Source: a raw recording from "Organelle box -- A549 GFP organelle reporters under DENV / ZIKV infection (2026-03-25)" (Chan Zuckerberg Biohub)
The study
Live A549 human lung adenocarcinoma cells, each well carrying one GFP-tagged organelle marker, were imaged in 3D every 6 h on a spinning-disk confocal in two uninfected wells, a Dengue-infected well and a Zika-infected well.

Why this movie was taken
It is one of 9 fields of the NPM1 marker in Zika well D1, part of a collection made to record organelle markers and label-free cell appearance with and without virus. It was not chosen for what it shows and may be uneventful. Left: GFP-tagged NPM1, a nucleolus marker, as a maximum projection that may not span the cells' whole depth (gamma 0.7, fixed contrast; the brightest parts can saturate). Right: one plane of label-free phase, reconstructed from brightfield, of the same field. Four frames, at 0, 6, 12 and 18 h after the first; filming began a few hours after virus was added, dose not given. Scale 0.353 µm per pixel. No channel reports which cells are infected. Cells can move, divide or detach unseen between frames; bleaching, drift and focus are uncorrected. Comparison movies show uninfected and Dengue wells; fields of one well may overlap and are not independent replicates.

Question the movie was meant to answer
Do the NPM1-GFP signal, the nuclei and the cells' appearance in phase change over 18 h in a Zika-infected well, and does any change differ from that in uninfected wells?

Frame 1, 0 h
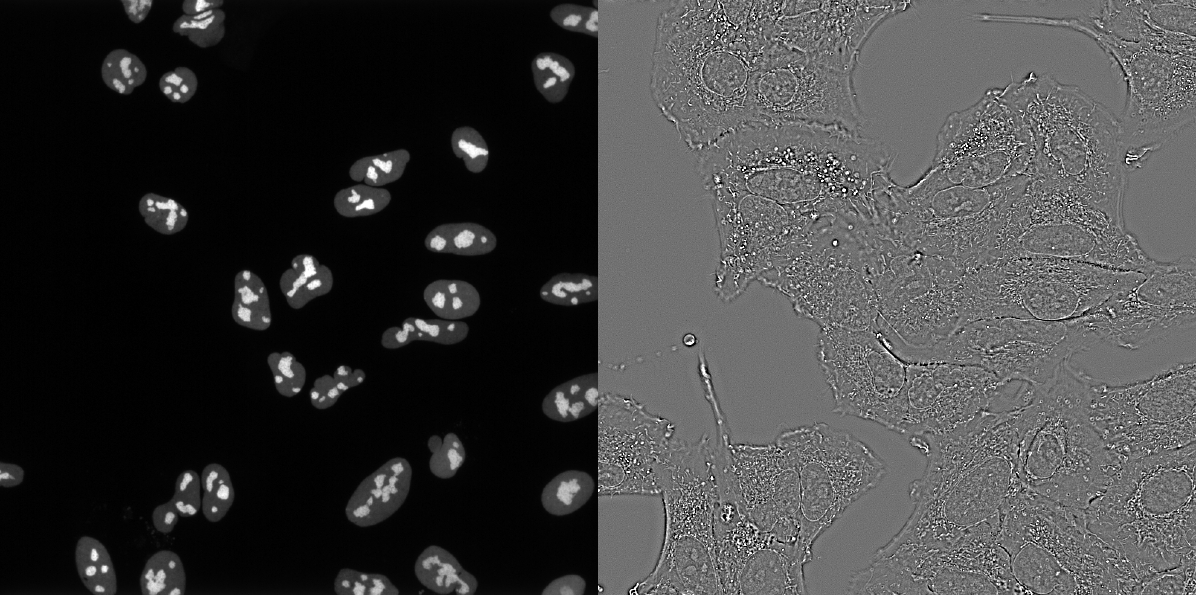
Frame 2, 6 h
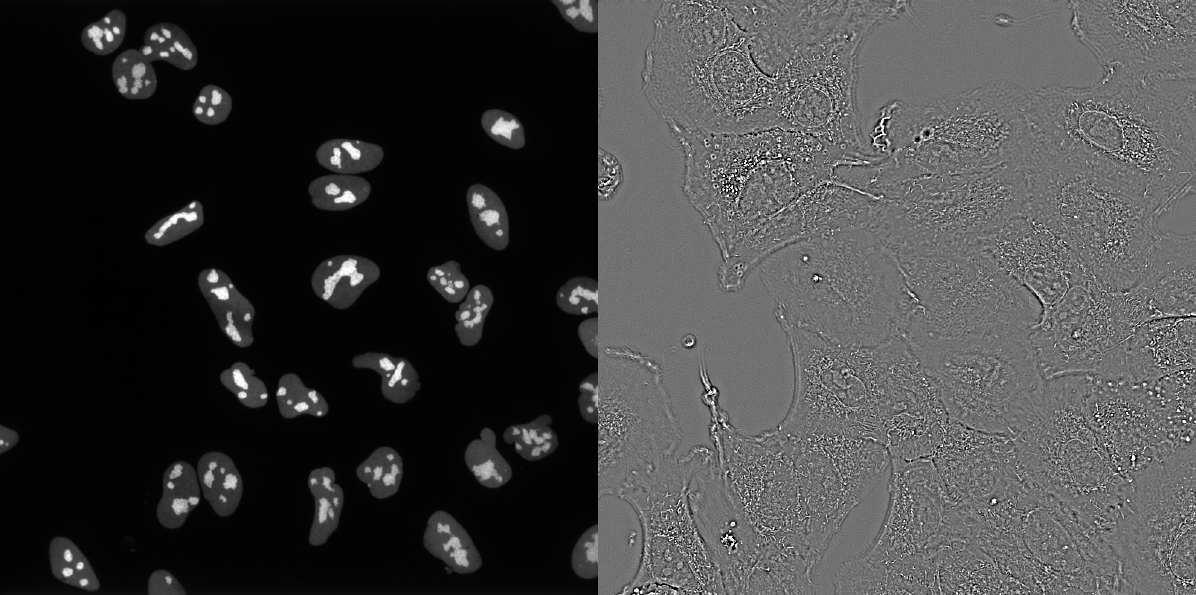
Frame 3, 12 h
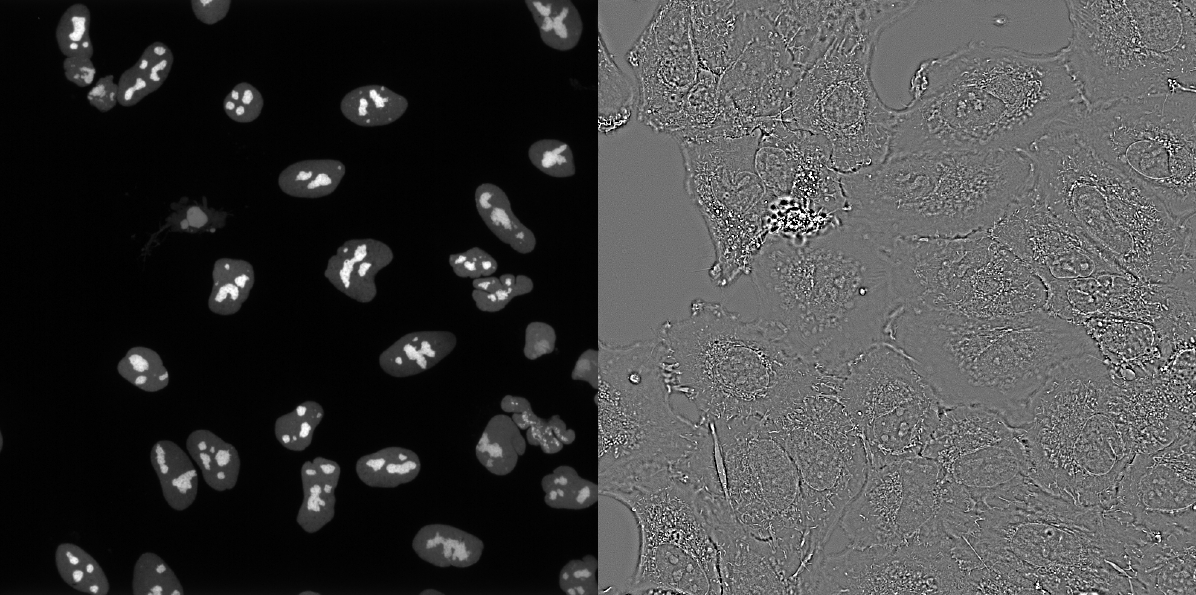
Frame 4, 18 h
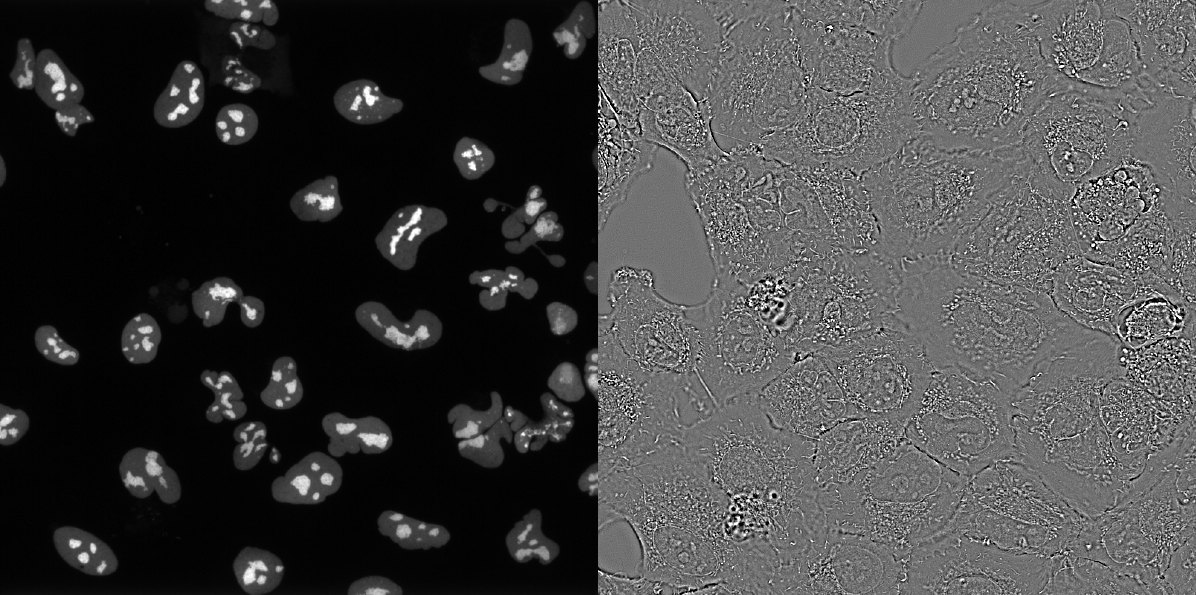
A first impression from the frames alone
Smooth, deep nuclear notching becomes common between 12 and 18 h while nucleoli stay large and NPM1-rich. Frames: strongly concave outlines rise from 3 of 21 nuclei or touching groups at 12 h to 12 of 27 at 18 h. The mid-field nucleus was beaked at 6 h, oval at 12 h and U-shaped at 18 h, so deformation is reversible and not a death sequence. Granular cytoplasm lies in some notches. Known: flavivirus replication compartments can collect beside the nucleus and rearrange the cytoskeleton. Inference: a perinuclear mass may indent an otherwise healthy nucleus. Uninfected fields at 18 h reach 1 of 21, 5 of 22 and 7 of 20, so the counts overlap. The smooth notch in a large nucleus is the distinguishing feature, not lobing as such.

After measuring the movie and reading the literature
Notched nuclei in Zika well, cause not shown
In one Zika-well field deeply indented nuclei rose from 1 of 17 to 12 of 25 between 12 and 18 hours, but the two other Zika-well fields examined show no such jump, uninfected fields also contain indented nuclei, and nothing in the movie shows which cells are infected.

First, what could not be tested: no channel marks infection, viral compartment, ER or lamina, so whether any notch faces virus is unknown. The tests that could be run did not separate smooth notches in the Zika well from uninfected ones (13/62 v 6/60 at 18 h, p=0.13), nor the cytoplasm inside them (p=0.30).

Seen: in the main field deep concavities rise from 1 of 17 nuclei at 12 h to 12 of 25 at 18 h once touching and mitotic objects are removed (p=0.006, nuclei treated as independent). The narrower class the reader cared about, one smooth notch, goes from 1 of 17 to 7 of 25 (p=0.11), with 3 of 16 already at 0 h. One mid-field nucleus, followed by position in a large flat cell, is notched at 6 h, convex at 12 h and U-shaped at 18 h, while its projected area grows and nucleoli stay bright. In that nucleus notching is not a step of dying, though rotation under a projection could explain part of the change.

Not seen: a repeat. Two other Zika-well fields lack the late jump (4/16 to 6/21; 5/16 to 3/16), and uninfected fields have smooth notches in 6 of 60 nuclei at 18 h, one as deep. The smooth notch therefore does not distinguish the infected well.

Against my reading: pooled concavities of any kind at 18 h are 21/62 in the Zika well and 10/60 in uninfected wells, about p=0.03 by hand and uncorrected, and smooth notches at 6 h are 7/47 v 1/43 (p=0.07). A real Zika-well excess is possible. But it is already there at 0 h (8/47 v 2/40), it comes from one well, and both conditions rise with time.

One of two nuclei beside dead-cell remnants has its notch facing the remnant, so the notches probably have more than one cause. One counted object may be two nuclei with a seam.

I commit to ordinary A549 irregularity with field and well variation as the main cause (about 55%), with a viral compartment contributing in about 35%. That idea is in print: PMC8699624 says the nucleus is typically distorted into a concave bean-like shape beside the Zika viroplasm. Related work puts the compartment beside the nucleus from 16 h and on one side of it in A549 (abstract). The record reports nothing on shape. A second infected well with double-stranded RNA and ER stains, notch direction scored blind, would decide.

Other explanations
(1) Zika replication compartment indenting the nucleus: about 35% that it contributes to the excess. For: published bean-shaped nuclei beside the viroplasm by 24 h after infection, roughly the age of the last frame (inference); the Zika-well excess at 6 and 18 h; granules by eye in the mid-field and bridged notches and the Zika notch texture p=0.012. Against: notches in uninfected wells and at 0 h; texture not different from uninfected notches, p=0.30. The deciding test, a stain for virus and ER, cannot be run here.
(2) Pressure from a dead-cell corpse on or inside the cell: 1 of 2 nuclei beside corpses at 18 h has its notch facing it (two-lobed, x150 y475, smooth oval at 12 h); at the bridged nucleus (x225 y300) the corpse is on the other side, and the mid-field nucleus has none. So about 10% as a general cause, plausible for one nucleus. Uptake or overlay is not resolvable in one plane.
(3) Segmentation or projection: touching pairs were removed by hand; the object at x500 y430 has a straight seam with mirrored nucleoli, is merged with a neighbour in the mask and may be two nuclei, yet counts in the 12 of 25. Bleaching is unlikely: median grey 61-64 in all four frames.

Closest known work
Nearest: PMC8699624 (opened, one passage): the Zika viroplasm is present in 79% of infected cells late v 23% at 12 h, and 'the nucleus is typically distorted into a concave bean-like shape adjacent to the viroplasm'; the text cites its Figure 1a-e,h and Movie S1 for this (not viewed). Same: concave nuclei late in Zika infection and the proposed cause. Differs: infection and viroplasm were stained there; here neither is. Left as new: only the possible reversal in one live nucleus with nucleoli kept.
PMC13288479 (opened, shape words gave no match; abstract): Zika vesicles cluster on one side of the nucleus in A549.
PMC10754076 (opened): perinuclear Zika compartments rising from 16 h after infection; shape words gave no match.
PMC13517270 (opened): toroidal compartment beside the nucleus; no nuclear-shape statement in the passages read.
PMC8534263 (opened): lobulated, indented MDCK nuclei without infection when microtubules or junctions are disturbed.
PMC10907354 (opened): crescent nucleus of the outer cell in entosis.

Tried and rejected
Solidity thresholds of 0.85-0.90 gave main 18 h 9/28 and UI2_2 11/26 at <0.90, so by that measure the uninfected field is higher; touching nuclei inflate both. Automatic corpse detection found the 12 h corpse but missed two seen by eye at 18 h, so its negatives are not used. Notch texture did not separate wells. Watershed splitting was not used, as it would cut lobed nuclei.

